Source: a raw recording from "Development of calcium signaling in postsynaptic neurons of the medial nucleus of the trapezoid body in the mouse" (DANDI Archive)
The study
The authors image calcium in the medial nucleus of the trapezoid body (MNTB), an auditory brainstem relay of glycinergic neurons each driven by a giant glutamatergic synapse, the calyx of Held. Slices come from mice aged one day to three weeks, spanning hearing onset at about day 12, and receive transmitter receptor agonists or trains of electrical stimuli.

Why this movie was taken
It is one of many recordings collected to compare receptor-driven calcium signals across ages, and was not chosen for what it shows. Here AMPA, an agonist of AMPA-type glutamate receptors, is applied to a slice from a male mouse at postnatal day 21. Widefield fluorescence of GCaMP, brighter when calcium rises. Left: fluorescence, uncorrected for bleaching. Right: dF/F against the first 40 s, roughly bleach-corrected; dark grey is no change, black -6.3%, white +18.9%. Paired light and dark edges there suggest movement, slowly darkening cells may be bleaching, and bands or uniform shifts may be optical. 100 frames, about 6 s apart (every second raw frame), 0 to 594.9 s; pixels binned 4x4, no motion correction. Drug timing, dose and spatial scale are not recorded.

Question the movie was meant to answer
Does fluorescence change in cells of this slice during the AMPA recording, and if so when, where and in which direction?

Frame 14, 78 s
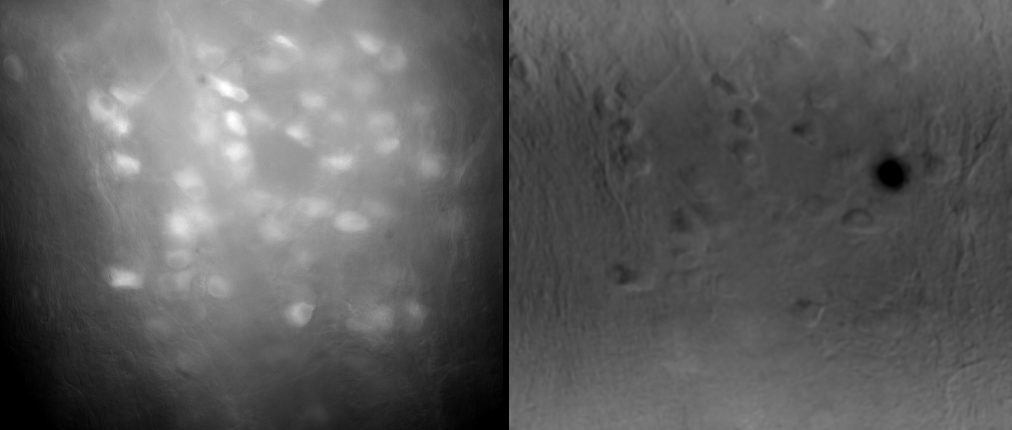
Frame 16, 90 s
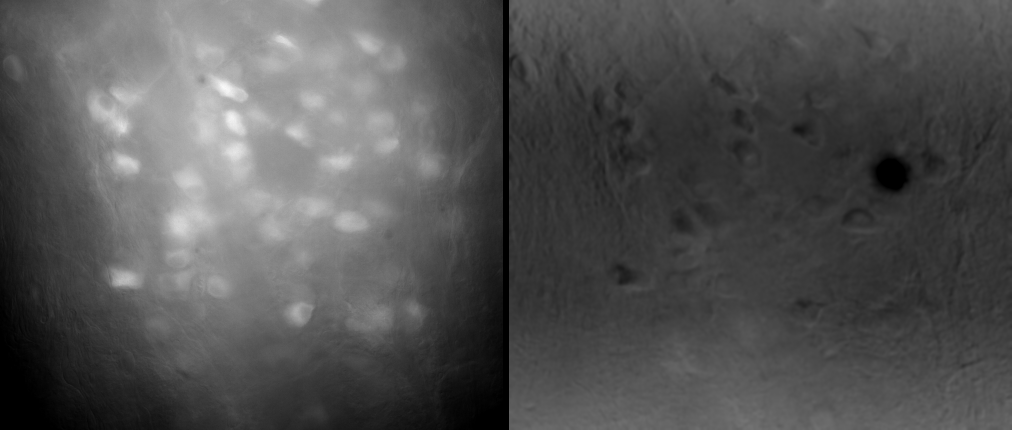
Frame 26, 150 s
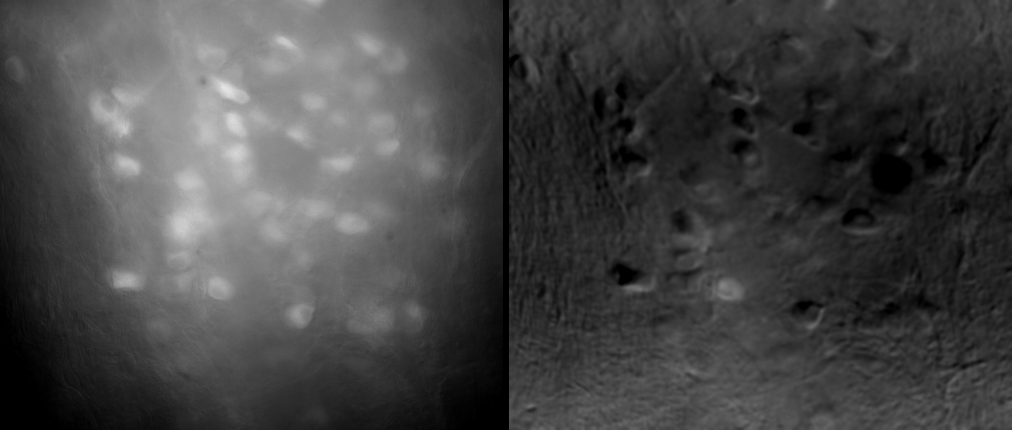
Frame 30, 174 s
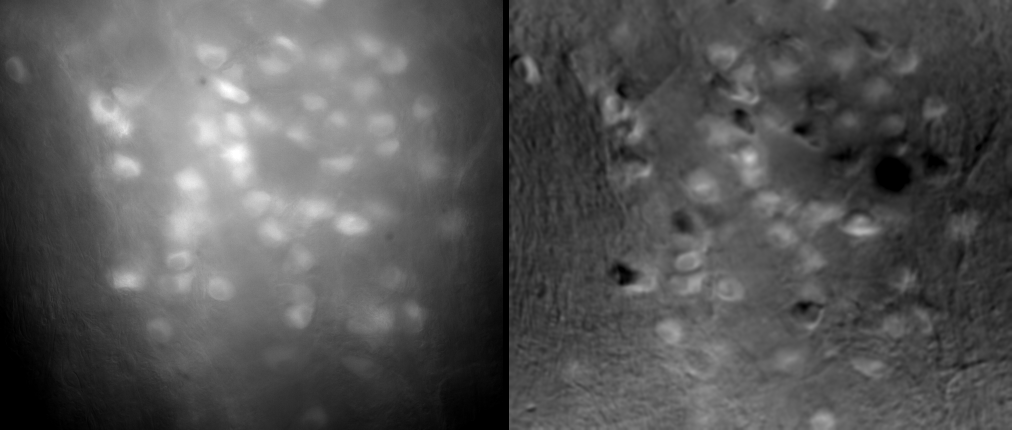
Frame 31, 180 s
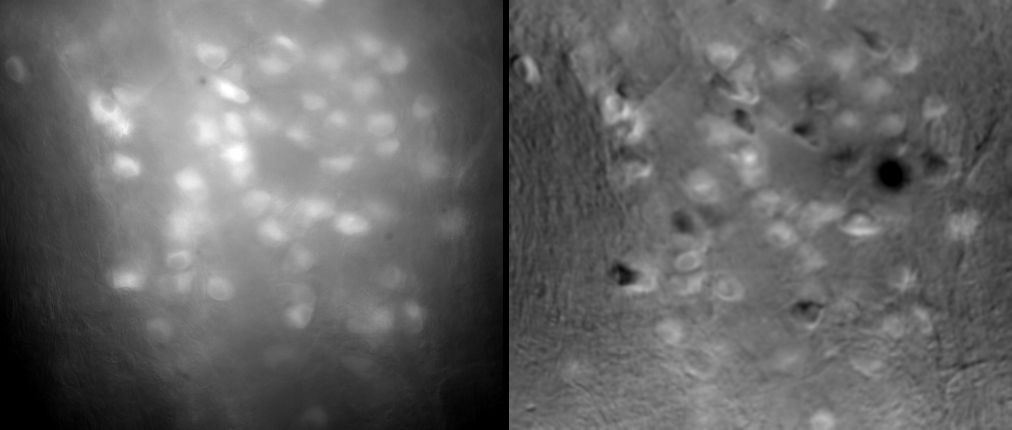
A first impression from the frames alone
One neuron abruptly and permanently loses its GCaMP signal about 100 s before the population response. Seen: the soma is steady through 48 s, reaches the dF/F floor by 60-66 s, has no matching light edge, and never recovers through 595 s. It does not join the rise at 168-180 s. Known: a failing membrane can release cytosolic indicator, and a fall from high to low calcium can also dim GCaMP. Inference: membrane rupture with dye loss fits best, because the loss is cell-shaped, complete within about 18 s and permanent, and the cell is silent during the shared response. No rise or swelling precedes it. A faint band-like brightening of the upper and lower field appears in the same 48-66 s interval, so a bath or mechanical disturbance at that moment should be considered.

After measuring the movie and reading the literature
One nerve cell suddenly goes dark
About 50 s into a mouse brain-slice recording, and roughly 110 s before its neighbours responded to the drug, 1 of 60 measured nerve cells lost about 70% of its calcium-sensor glow in under 20 s and nearly 90% within a minute, probably because it died, though no test of death was available.

What could not be tested comes first. There is no death dye, no structural red channel and no full-rate data, and a search for a cloud of escaped indicator found none, although an injected cloud stood only 1.3 to 1.7 standard deviations above null positions. Death is therefore inferred, and membrane rupture more so.

The disappearance itself is real. One of 60 measured somata, a blurred cell at the margin of the MNTB field, holds steady for 48 s and then fades with a time constant near 12 s, leaving about 12%. The next most reduced soma kept 84% when this one kept 22%. Before the drug response its contrast was lower than that of all 59 others. It fades in place, without movement or widening, in the uncorrected panel. Baseline correction and display clipping make it look faster and more complete than it is, but cannot create it. Taking every second frame could hide a calcium spike or halo shorter than 6 s. The bands near the event are a recurring brightness toggle.

Death of a slice neuron with loss of cytosolic GCaMP6f fits best. The first reader's supporting arguments are weaker than they looked. Failure to join the AMPA response is not unique: 8 of 60 somata showed no rise and this one ranks fifth lowest. Permanence is clear for several minutes, but by the end all somata have faded and one other had lost nearly as much of its contrast. The cell was brighter than 44 of 59 others at the start, so a calcium-loaded cell whose calcium then fell is possible, as is a cell leaving the focal plane along the optical axis.

The loss came about 110 s before the population response, which argues against AMPA as the cause, but drug times are not stored. No other opened movie (0 of 5) showed an equally complete loss. Two of five showed weaker fades, residuals near 0.37, that remain candidates. A uniform criterion flagged cells in every movie, and the four extra flags I inspected were drift or gradual fading, so no rate can be given.

The parts of the source paper that I read do not report it; the authors average 8-12 in-focus cells. The nearest paper opened, PMC12034461, already uses loss of a neuron's fluorescence as a marker of death, and PMC11232372 documents injured, unresponsive neurons in acute slices. What remains new is the timing of a single event, useful mainly as a quality-control warning.

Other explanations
1. In-cell loss of emission during death (degradation, acidification, quenching), about 18%. For: no halo; dying neurons are scored by 'fluorophore quenching' in print. Against: nothing measured separates it from leakage.
2. Fall from sustained high to low calcium in a living cell, about 9%. For: baseline contrast was above 44 of 59 others, so the cell may have been calcium-loaded; lack of AMPA rise is not unique. Against: residual contrast is below every other resting soma before the response, and stays low.
3. Cell or debris detaching or leaving focus, about 9%. For: the soma is blurred and its side of the focal plane is unknown; axial escape cannot be tested in one plane. Against: fade in place over about 5 frames, no dipole, shift or broadening.
4. Processing or imaging artefact, about 2%. The dF/F baseline, bleaching correction, 4x4 binning, 1-in-2 frame selection and contrast clipping could exaggerate speed and completeness, but cannot remove one soma from the uncorrected left panel while 59 others keep at least 84%. Taking every second frame could hide a calcium spike or halo shorter than 6 s.

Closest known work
Nearest opened: PMC12034461 (keyword passages), which scores neuronal death by 'fluorophore quenching', with caspase dye activating in quenched neurons. Same: loss of one cell's fluorescence read as death. Different: organotypic or in vivo hypoxia-ischaemia, followed over days with constitutive mRuby.
PMC11232372 (opened, abstract and Methods passages): injured GCaMP-filled and propidium-iodide-positive cells are abundant near the surface of acute neonatal slices, and the filled cells do not join network activity. Different: neonatal cortex; no seconds-scale disappearance in the passages read.
PMC10307626 and PMC10987646: search abstracts only, plasma membrane rupture in lytic death.
Left as new: only the timing (tau about 12 s at 6 s sampling) of one loss in one P21 MNTB soma.

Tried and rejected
- Halo of escaped indicator: negative and underpowered, with injected halos and null positions.
- First loss detector in six movies: most flags were defocus, gradual fading or brightened neighbours.
- Uniform 50%-in-30-s criterion: 21 hits across six movies; non-specific because a fixed ROI loses drifting cells; four extra hits inspected and rejected.
- Mechanical jolt at 50-65 s: no registration step above 0.3 px at frames 9-12; small jitter of up to about 0.9 px comes later, at frames 14-18.
- Matching rec_16244186 to the main field: no match, peak correlation 0.12-0.16.
- First script and first detector gave an error or no output.

